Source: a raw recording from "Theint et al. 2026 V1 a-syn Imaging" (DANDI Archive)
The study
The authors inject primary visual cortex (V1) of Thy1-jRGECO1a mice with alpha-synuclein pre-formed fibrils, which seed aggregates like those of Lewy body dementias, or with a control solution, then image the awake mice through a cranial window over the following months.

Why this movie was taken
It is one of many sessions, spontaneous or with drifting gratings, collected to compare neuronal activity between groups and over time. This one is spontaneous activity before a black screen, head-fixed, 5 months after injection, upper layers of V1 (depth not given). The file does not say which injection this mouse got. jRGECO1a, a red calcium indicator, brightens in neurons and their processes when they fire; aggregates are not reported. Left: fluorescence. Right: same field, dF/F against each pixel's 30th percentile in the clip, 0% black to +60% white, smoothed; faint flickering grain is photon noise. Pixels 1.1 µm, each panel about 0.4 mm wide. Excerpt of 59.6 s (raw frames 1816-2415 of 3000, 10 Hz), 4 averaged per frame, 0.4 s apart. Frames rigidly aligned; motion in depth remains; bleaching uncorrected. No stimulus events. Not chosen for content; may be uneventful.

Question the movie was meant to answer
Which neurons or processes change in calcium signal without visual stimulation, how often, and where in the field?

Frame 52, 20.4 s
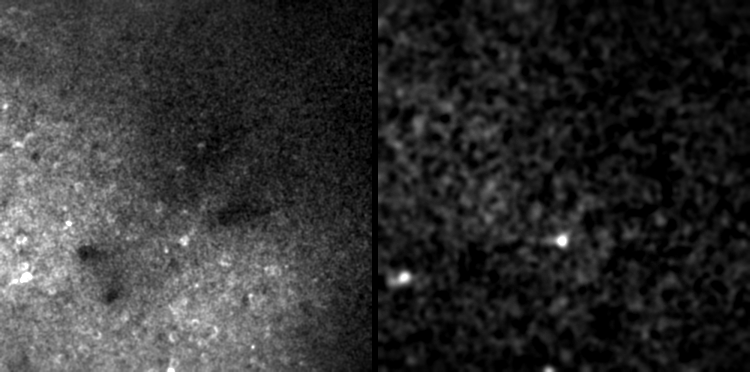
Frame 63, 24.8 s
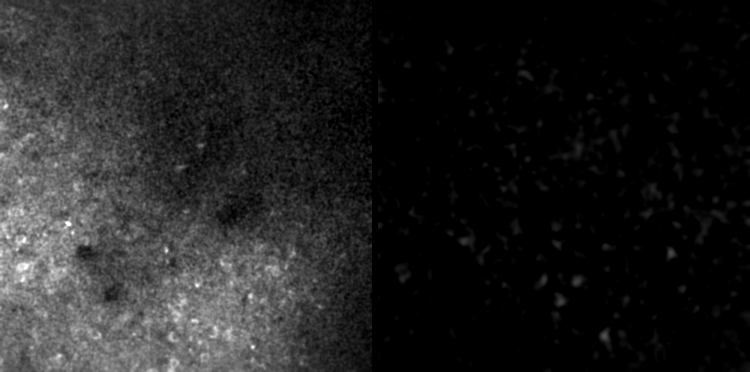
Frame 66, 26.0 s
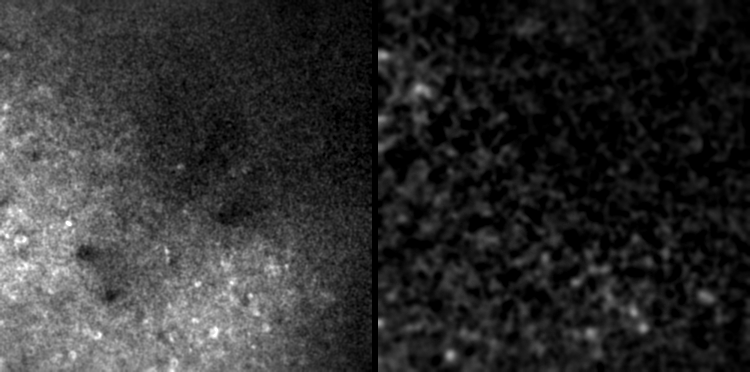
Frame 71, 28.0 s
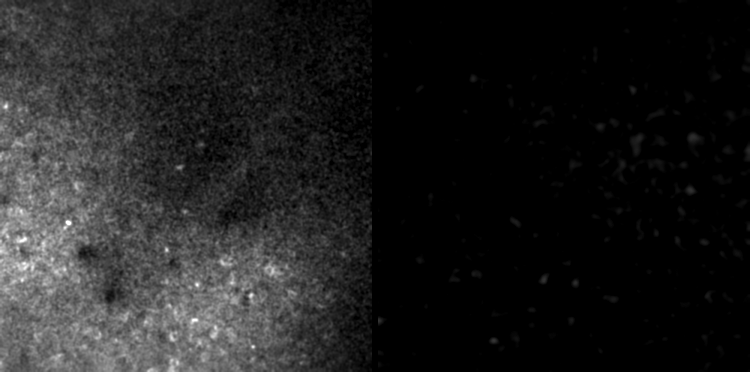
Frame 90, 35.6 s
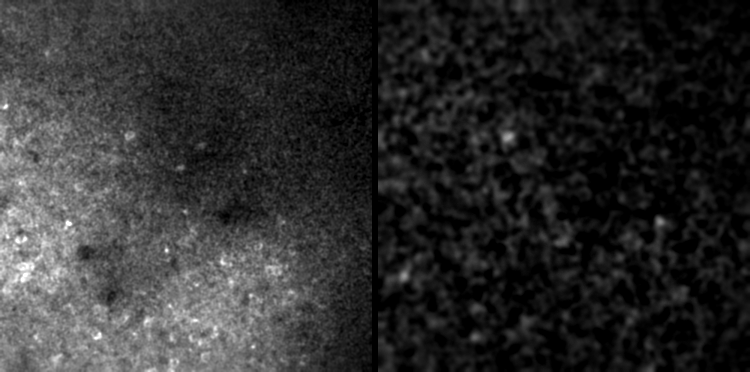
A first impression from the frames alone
The longest somatic signal begins inside the longest stretch of low neuropil, soon after a tissue displacement. Most sampled frames from 24.8 to 30.4 s are dark in dF/F, apart from the recovery and displacement around 25.6 to 26.8 s. In that quiet one lower-edge neuron is raised at 29.2 s and bright from 30.4 to 32.0 s. The general trend is that lows have few active somata, so this cell is an exception in timing as well as duration. A neuron that spikes persistently when shared drive is withdrawn could be released from inhibition or belong to a post-movement state (inference). A persistent rise in that one cell from slow calcium clearance is the rival explanation.

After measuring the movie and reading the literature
Long solo firing as the network revives
In awake mouse visual cortex one neuron stayed bright for about four seconds while the activity around it was low, but it started as that activity was already recovering and nothing else it did in two recordings marks it as firing when the network falls quiet, so it looks like one ordinary long burst.

What cannot be tested comes first: running and pupil are absent from the record, the other spontaneous movie of this mouse shows a different field, and the source paper could not be read. Cause and mechanism are inferred.

What is seen is one event of one neuron among 125 detected cells. A ring-shaped soma near the lower edge lit up for four seconds while its surroundings were dim. It is the longest somatic event of the minute (1 of 335; next 3.2 s), inside the longest stretch of low field signal, 27.2-32.4 s. Neuropil subtraction leaves its size unchanged, neighbours do not brighten and sharpness is normal. There is no projection; averaging to 0.4 s could join close bursts, and 'longest' holds only for this excerpt.

The timing needs amending. The field bottomed at 28.4 s; the cell switched on at 29.2 s, when the field had risen from -9.4 to -2.4%. It did not fire as drive was withdrawn. Nor was it alone: about seven cells per frame were active, against 8.4 on average.

Slow clearance explains it poorly. The signal climbs to its maximum 2.4 s after onset, then vanishes within 1.6 s. Thirteen isolated peaks in another session fall below half in 0.4 s; four in this clip have slower, probably overlapping tails. The published decay is fast. A spike train is the simplest inference.

Is the cell an opponent of the network? Its lagged correlation of -0.40 is the most negative of 119 cells, but without the event it is -0.17 (p=0.25). Zero-lag coupling goes from the 3rd to the 12th percentile, so even weak coupling is not established. The same cell was re-found in one grating session a month earlier, its footprint within 1 px of prediction. There it rises with the field (+0.41) and is near baseline in lows. Visual drive may explain that, but no stable opposition is shown.

One measurement goes against chance: the cell is slightly higher after troughs even without the event (0 of 139 shifts). It was chosen afterwards, ranks third of 119 cells, and the test gives p=0.165 in the grating session.

None of five other movies gives a confirmed somatic repeat; the one candidate is a small spot, not a soma. The nearest paper opened, PMC6557841, already describes network-uncoupled active neurons in mouse V1; cells reduced by running in darkness are also known. All that is left as new is this event, with no evidence for disinhibition or synuclein pathology.

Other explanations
1. Post-trough rebound or post-movement state: about 17%. For: the cell is higher 0.4-1.6 s after 11 field troughs (+2.9%, p=0.043; without the event +3.05%, 0 of 139 shifts); correlation with image shift 0.3-0.4, p=0.023. Against: chosen afterwards; rank 3 of 119 cells, and this cell was picked for such an event; p=0.165, rank 21 of 164 in the grating session; the shift correlation falls to 0.1 or less without the event.
2. Release from inhibition when shared drive is withdrawn: about 5%. Against: silent in the trough, starts on recovery, no preference for lows without this event. For: the -0.40 lagged correlation, one event.
3. Slow calcium clearance: about 3%. Against: the event climbs to its maximum 2.4 s after onset, then falls from 0.91 to -0.03 in 1.6 s; 13 isolated peaks in the other session fall to 0.47, 0.23 and 0.08 at 0.4, 0.8 and 1.2 s; published half-decay in this line 110-180 ms. For: the 4 isolated peaks in this clip have slower averaged tails (0.61, 0.35, 0.49, 0.33), probably because further transients follow; the cleanest (22.4 s) goes 27, 11, 5. A decay specific to this session is not fully excluded, but cannot make the late rise.
4. Motion or focus artefact: about 3%. Small shifts do overlap 29.6-32.0 s, but surround and neighbours stay flat and sharpness is normal.
5. Synuclein-related prolonged activity: about 2%, untestable; injection not stated.

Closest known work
Nearest: PMC6557841 (passages opened): mouse V1 layer 2/3 contains spontaneously active but network-uncoupled cells, including a subset of SST interneurons. Same: a V1 neuron active apart from the local population. Differs: cell types known, uncoupling shown electrically; here one event in a cell of unknown type, uncoupling not established. Left as new: only this single event.
PMC5030095 (passages opened): in darkness 10% of mouse V1 excitatory neurons decrease during locomotion. Differs: running was measured.
PMC13171287 (passages opened): macaque V1/V4 soloists and choristers and ON-OFF states; some cells change coupling with condition. It cites Okun 2015 for the concept, not opened. Differs: electrophysiology, attention task.
PMC6181368 (passages opened): Thy1-jRGECO1a decay, used for kinetics.
PMC8643497 (passages opened): fibril-seeded mice with raised spontaneous activity and synchrony in somatosensory cortex; no single long events in lows in the passages read.

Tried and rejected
Slow clearance. Motion as trigger: carried by the event. Stable anti-network cell. Stable weak coupling: not established once the event is removed.
Second apparent cell active in the trough at (166,280): raw trace 5-26%, irregular, partly from normalising to a dimmed surround.
Repeat in rec_16235945 (11.2 s from 48.8 s, inside its longest low, chance 7%): it is a small faint spot, neighbours change brightness, and the corrected trace drifts up before onset and stays raised after the field recovers. Rejected as a somatic repeat.
Long events preferring lows: events of 2 s or more in the longest low number 2 of 19 in the main movie (the second is the weak cell above) and 0 of 17, 0 of 3, 1 of 2 (the spot) and 0 of 51 in four others. Onsets lie at slightly high field in all five (mean percentile 0.54-0.64). The fifth other movie, rec_16236208, was scanned with a stricter cell threshold: its longest event (2.0-6.8 s) is outside its longest lows.
Against this general trend: 2 of the 10 longest events of the main movie begin below the 20th percentile of field, the event and that weak cell.

